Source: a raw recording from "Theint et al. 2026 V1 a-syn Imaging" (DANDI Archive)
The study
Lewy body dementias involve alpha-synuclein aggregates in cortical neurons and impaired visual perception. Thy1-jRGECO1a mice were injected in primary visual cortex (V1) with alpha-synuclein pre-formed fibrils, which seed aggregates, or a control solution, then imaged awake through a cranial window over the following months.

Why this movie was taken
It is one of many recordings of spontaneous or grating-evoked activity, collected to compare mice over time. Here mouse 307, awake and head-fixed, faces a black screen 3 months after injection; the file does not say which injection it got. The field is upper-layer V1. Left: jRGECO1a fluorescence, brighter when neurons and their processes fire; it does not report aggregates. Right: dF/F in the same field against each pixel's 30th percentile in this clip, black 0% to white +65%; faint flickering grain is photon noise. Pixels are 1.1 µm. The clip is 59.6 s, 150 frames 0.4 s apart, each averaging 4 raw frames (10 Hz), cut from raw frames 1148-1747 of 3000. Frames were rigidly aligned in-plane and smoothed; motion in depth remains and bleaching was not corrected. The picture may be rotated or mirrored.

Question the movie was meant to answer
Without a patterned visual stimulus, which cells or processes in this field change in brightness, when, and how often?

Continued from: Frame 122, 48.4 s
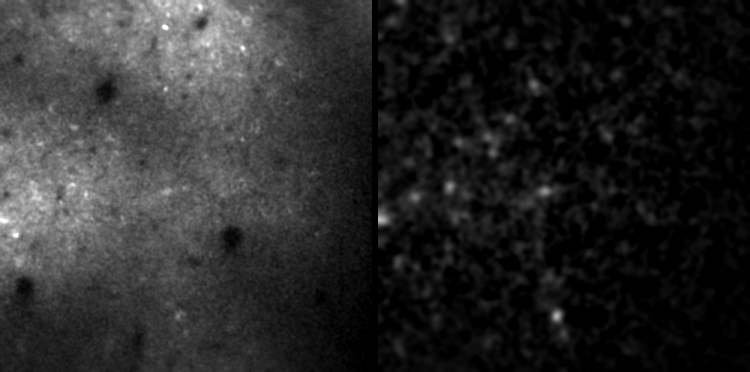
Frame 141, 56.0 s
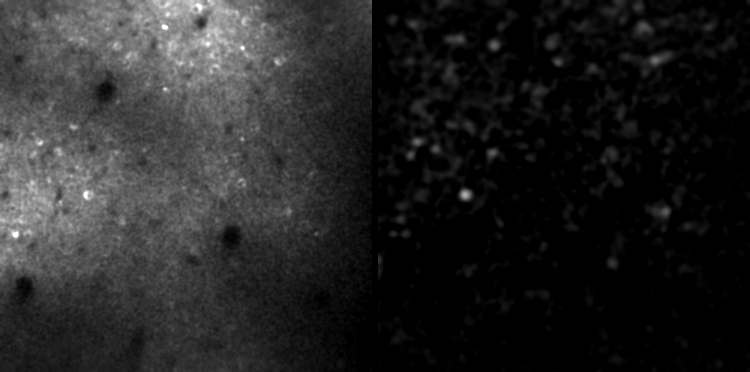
Firing remains sparse and passes mainly among neurons on the left side and near the upper edge. The streak of 48.4 s fades over the next two samples, as a calcium transient would, and the lower ring and left-edge site are gone by 49.6 s, when only a right-side soma stands out. A left-side cell peaks at 50.4 s and then holds a steady signal to 52.4 s, probably sustained by continued or repeated spiking, before it fades.

Several sites, mainly upper and left, brighten together at 52.8 s with little neuropil rise. Neuropil then sinks to or below baseline almost everywhere by 53.6 s, yet a left-edge soma is at the top of the scale at 53.2 and 53.6 s and fades stepwise over the next two samples, a course that favours real firing. Neuropil returns across the upper two-thirds by 54.8 s, which rules out bleaching as the main cause of the dip; steady puncta hardly change, so fluctuating input is more likely than movement in depth. Two upper somata rise with it, peak at 55.2 s and are weak by 56.0 s, while a left-middle ring, faint at 54.8 s, becomes strong as neuropil falls again. That opposite change favours real firing in the ring.

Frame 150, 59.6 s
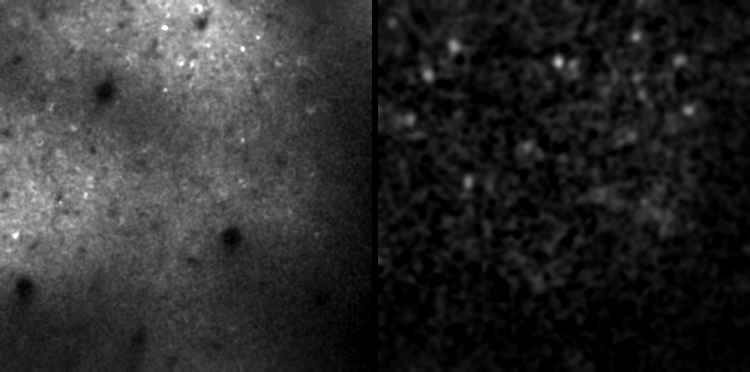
The network first falls quiet again, then ends with many neurons brightening together. The left-middle ring is weaker at 56.8 s and at baseline by 57.2 s, fitting calcium clearance after firing. An upper soma beside the vessel is raised at 56.8 and 57.2 s, then fades. Another upper soma flashes at 58.0 s and is weak by 58.4 s. A right-side site is moderately raised in most samples through 59.2 s, even while neuropil is low at 57.6 and 58.4 s, so continued or repeated spiking is likely there, although its position wavers.

Neuropil returns at 59.2 s, except along the upper edge, and covers most of the patch by 59.6 s as about ten sites, mostly in the upper half, brighten. The shared rise is still less than half as large as the strongest earlier bursts. Two of the sites were already faintly raised at 59.2 s, so new or repeated firing is plausible. The right-side site becomes diffuse at the same time, so a small focal shift may also help to reveal some rings.

With no later frames to show decay, this last group event stays provisional. Across the clip, brief firing in changing sets of single cells, often riding on fast shared bursts, is the firmer result.

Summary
Neurons in this patch of awake visual cortex fire sparsely, in changing combinations, while the animal faces a black screen. Spikes admit calcium, which brightens jRGECO1a; clearance then dims it. Recurrent and long-range input and behavioural state probably decide who fires. A few sites are raised at 0.0 s. Neuropil and many cells rise together in short bursts, largest at 6.4-7.6, 17.2, 26.0, 35.2-35.6 and 39.2-39.6 s, with smaller ones such as 22.8, 32.0 and 59.6 s. Between them activity passes among small sets, such as upper-edge and lower-left somata at 18.4 s. Bursts often end within one or two samples (23.2, 26.4, 33.2 s). That is fast, but jRGECO1a in other Thy1 mice halves in 0.11 to 0.18 s (PMC6181368), and at these drops, about 9% on average, the steady puncta keep their contrast. Fluctuating shared input, not movement in depth, is therefore the likelier main cause. Modest focal shifts probably add to the changes near 17-19, 40.4-40.8 and 50 s. After about 42 s both the bursts and the single-cell events become weaker or rarer, with little bleaching; slow drift in depth may contribute.

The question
The movie answers this largely for the cells in focus. Scattered somata change most: about 100 sites rise at least 40% above the surrounding neuropil, giving roughly 210 events. About three quarters last one or two samples (0.4-0.8 s) and nearly all no more than 1.6 s. Most sites are caught once or twice in the minute; the busiest, an upper-right soma, fires in about 11 bouts. Onsets run at 17 to 33 per 6 s until 42 s and about 11 afterwards. Neuropil rises and falls every second or few, with no fixed rhythm, and more cells are active when it is high (correlation 0.6). These are minimum counts, because weak events are missed and nearby bouts merge. The clearest courses are a soma fading from 8.0 to 9.2 s, a right-hand cell at 34.0 and 35.2 s, and a lower cell at 38.0 and 39.6 s. Dendritic activity is only hinted at, as at 48.0-48.8 s. Other mice recorded the same way show similar fast swings, and treatment effects cannot be judged from this one animal.

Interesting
1. Several compact puncta stay bright in place from 0.0 to 59.6 s without matching dF/F rises. They are probably indicator held in lysosomes, where jRGECO1a collects with LAMP-1 (PMC4846379), also in Thy1 lines (PMC6181368); autofluorescent lipofuscin is possible. The steadiness is clear; the identity is a guess. A second emission channel, then LAMP1 staining, would test it.

2. One upper-edge ring is raised at 0.0, 6.8, 13.6, 18.4, 20.4, 22.0, 32.0, 36.4 and 58.0 s with different partners, as if one neuron joins several ensembles. A smaller ring touches it and is visible beside it even when the first is bright, so the faint displaced ring at 27.6 and 59.6 s is this neighbour. My confidence that it is one neuron is moderate. Fast volumetric imaging would confirm it.

3. Some somata strengthen while neuropil falls, as in the left-middle ring at 56.0 s, although most cells follow the shared signal. Local firing may be partly independent of shared input to the patch. My confidence is moderate for that ring and low as a general rule. A calcium-insensitive reference dye with pupil and running records would separate activity, state and motion.

